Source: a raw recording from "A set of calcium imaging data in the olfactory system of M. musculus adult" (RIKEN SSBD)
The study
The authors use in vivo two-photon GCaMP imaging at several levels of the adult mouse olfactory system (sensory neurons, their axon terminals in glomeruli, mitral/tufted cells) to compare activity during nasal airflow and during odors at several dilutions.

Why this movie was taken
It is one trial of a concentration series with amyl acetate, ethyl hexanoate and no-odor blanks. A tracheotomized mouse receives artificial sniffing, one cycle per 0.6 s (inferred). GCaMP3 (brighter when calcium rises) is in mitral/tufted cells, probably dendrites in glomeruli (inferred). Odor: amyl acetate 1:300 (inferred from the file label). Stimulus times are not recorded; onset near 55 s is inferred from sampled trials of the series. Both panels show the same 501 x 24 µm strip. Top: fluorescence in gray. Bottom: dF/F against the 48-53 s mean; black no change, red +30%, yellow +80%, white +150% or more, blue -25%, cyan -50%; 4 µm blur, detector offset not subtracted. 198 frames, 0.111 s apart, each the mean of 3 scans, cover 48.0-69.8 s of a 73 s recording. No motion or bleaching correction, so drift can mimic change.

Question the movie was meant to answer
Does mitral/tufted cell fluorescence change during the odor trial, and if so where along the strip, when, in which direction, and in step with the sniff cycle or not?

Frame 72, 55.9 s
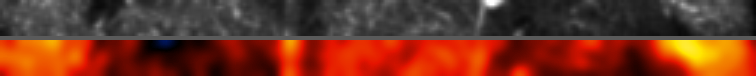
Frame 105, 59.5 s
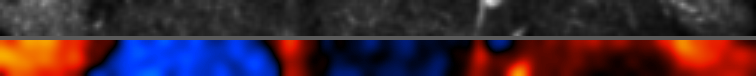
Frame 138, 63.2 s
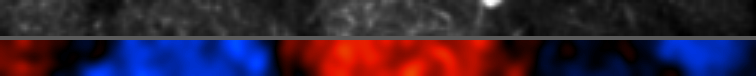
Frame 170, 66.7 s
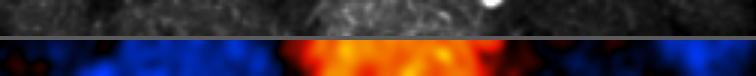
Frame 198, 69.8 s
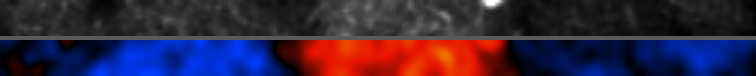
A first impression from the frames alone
Two excitations of one glomerulus with about 5 s of near-normal airflow cycling between them. Seen: the middle dendrites jump to about 85% by 55.4 s and shrink sniff by sniff. From about 57 to 61 s they sit near baseline, then return as larger pulses that build over several sniffs and outlast the movie. During the quiet gap the weak sniff pulse survives (slightly below baseline at 59.5 s, above it at 59.7 s) at about its pre-odor size. Inference: sensory neurons silenced by depolarization block should also lose their airflow pulse, so the surviving pulse argues against complete block. It fits better with excitation cancelled by inhibition at the same mean level, or with a partly adapted input. Release from that inhibition at odor end, or lingering odor falling back into an effective range, could give the second phase. By my earlier notes, similar sizes at 1:100 and 1:2700 make a simple concentration window less likely.

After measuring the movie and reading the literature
Glomerulus fires, quiets, then fires after odor
In one glomerulus of one mouse, amyl acetate at all three dilutions tested caused a burst of brightness, then about 3-5 seconds near the starting level during which small pulses came roughly 140 ms earlier in each sniff, and then a second, lasting brightening that began near the inferred end of the odor.

Not testable here, and stated first: whether the cause lies in the nose or in the bulb. No sensory-terminal imaging, odor trace or duration series is available among the movies.

What is seen is solid for one glomerulus. Its mitral/tufted dendrites brighten within a sniff of amyl acetate, fall over about 2 s, stay near the pre-odor mean, then brighten again over about 2 s and remain bright to the end of the movie. This happened in 3 of 3 amyl acetate trials, 0 of 1 blank and 0 of 1 ethyl hexanoate trial. The near-baseline period lasts 4.9 s at 1:100 and 1:300 but 2.9 s at 1:2700. Frame averaging, display coding and drift do not produce it.

The first reader saw normal airflow cycling in the gap. A pulse of at least pre-odor size is there, but in 3 of 3 trials its peak comes 132-144 ms earlier. It slides back from about 60 s, and the second phase has pre-odor timing at 3-4 times the amplitude. Complete sensory block is unlikely. However, an unchanged airflow pulse plus an added early component would look the same, and the pre-odor pulse may itself include residual odor or background light: in the blank this glomerulus pulses at only 0.10 of its neighbor, against 0.36-0.48 in the odor trials.

The second rise starts about 1 s after the right-hand glomerulus loses its response; its 20% point is 7.06-7.10 s after odor onset at all dilutions. With fixed thresholds 1:2700 rises up to 0.4 s earlier. Passive clearance of a 27-fold range should shift it more, if the inferred dilutions hold, so clearance is disfavored rather than excluded.

I favor odor-driven inhibition released at odor end (inference, about 50%). A suppressed neighbor supports it. Against it, the strongly excited right-hand glomerulus shows a similar phase advance (77-90 degrees), so early timing may simply reflect odor drive. Sensory adaptation or partial block is a close rival (about 33%), helped by nearly equal peaks across dilutions and by published glutamate imaging in which suppression is mostly already in the input (PMC8059884).

Persistent OFF responses in mouse glomeruli, with release of inhibition proposed, are published (PMC13066794), and offset responses were reported earlier (PMC3578271). What remains possibly new is the early-shifted gap pulse within an ON-gap-OFF sequence seen at three dilutions. The source paper was not available, and its figure may show it.

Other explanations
1. Sensory-neuron origin: adaptation or partial depolarization block under near-saturating odor, recovering at offset (about 33%). FOR: peaks nearly equal across dilutions; brief firing at the start of each inhalation would give an early pulse; the gap is shallower and shorter at 1:2700 (mean +0.21 against +0.10; 2.9 against 4.9 s). AGAINST: the net gap pulse is not reduced, and the second phase lasts more than 7 s.

2. Passive odor clearance as timer of the second onset (about 12%). AGAINST: exponential clearance predicts 3.3 time constants of shift over 27-fold; the 20% point moves 0.04 s. FOR: fixed thresholds move up to 0.4 s in the predicted direction at 1:2700, though not between 1:100 and 1:300 at low thresholds; even 0.4 s implies a time constant of about 0.12 s, hard to square with a 7 s phase. Depends on inferred dilutions reflecting vapor. Residual odor could still feed the second phase without timing it.

3. Motion, focus, splice, projection or display artefact of the two phases (under 3%). Each frame averages 3 scans (0.111 s), which damps but does not shift a 0.6 s pulse differently between windows; gamma and color coding do not matter. Neighbors change in opposite directions.

4. Shared background light shaping the pulse phase (about 10% as the main cause of the advance). M's pre-odor pulse may contain L2 light. Subtracting 0.3 x L2 enlarges the advance (96-124 degrees) but also creates one in ethyl hexanoate (49 degrees) and shifts the late phase (19-44 degrees); subtracting 0.5 x L2 or the dark gap does more. The blank bounds this: its M/L2 pulse ratio is 0.10, so 0.3-0.5 probably overcorrects, if the blank's slightly different field is comparable.

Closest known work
Nearest opened: PMC13066794 (passages). Mouse mitral/tufted dendrites in glomeruli; OFF responses lasting seconds, anticorrelated with ON responses; release of odor-evoked inhibition proposed. Same: structure imaged, persistent OFF excitation, proposed mechanism. Differs: fixed concentrations (scaling stated as untested) and no sniff-phase analysis in the passages read; here one glomerulus is excited at both ON and OFF. Left as new: the ON-gap-OFF sequence at three dilutions and the early-shifted gap pulse, in one glomerulus.

PMC3578271 (opened): glomerular regions 87% ON, 11% inhibited, 2% OFF; OFF latency follows stimulus duration. Differs: juxtaglomerular calcium dye, no ON-gap-OFF or sniff phase in the passages read.

PMC8059884 (opened): glutamate onto mitral/tufted dendrites adapts, is suppressed or biphasic; calcium suppression nearly always has glutamate suppression. Supports rival 1.

PMC6397952 (opened): mitral/tufted cells signaling concentration decrements. Differs: awake spikes, single sniffs.

PMC4672005 (opened): concentration and adaptation shift mitral/tufted latency along one axis. In that scheme adaptation resembles dilution, which delays; here the pulse advances.

PMC12236928 (opened): later-in-sniff input is suppressed by earlier-activated glomeruli, which would favor an early surviving pulse. No offset phase in the passages read.

PMC6597857 (opened, one passage): artificial-inhalation dynamics; feedforward inhibition suggested.

PMC4585128 (not opened; abstract): habituation after 30 s odor, reduced peripheral input by title.

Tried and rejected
Rejected: period mismatch (shift 53-84 degrees for periods 0.598-0.601 s; pre-odor sub-windows within 5 degrees in the amyl acetate trials); gamma or color display (same shift in raw gray and color panel); waveform narrowing (half-width 294-306 ms in the gap, 306-315 ms before); different processes carrying the two excitations at this resolution (map r 0.85-0.92).

Narrowed after checking: (a) 'not an airflow pulse' became 'net pulse shifted', since superposition is not excluded; (b) strict dilution independence became approximate, because fixed thresholds differ by up to 0.4 s; (c) phase advance as evidence for inhibition was dropped, because excited R2 advances too (77-90 degrees); (d) the specificity of the advance to amyl acetate depends on no large background subtraction.

Other measurements against or complicating: ethyl hexanoate M is delayed 28-29 degrees in the late window. M's pulse in the blank is only 0.10 of L2's, against 0.36-0.48 in the odor trials, so its pre-odor pulse may include residual odor or carry-over, or the blank is at another depth (about 2 px vertical offset, texture r 0.83). The blank itself shows changes in L1, L2 and R2 from about 55 to 62 s (R2 -0.27), so a valve, flow or contaminant change accompanies the trial window.

Not runnable: duration series, sensory terminals, photoionization trace. Trial order and intertrial times unknown.

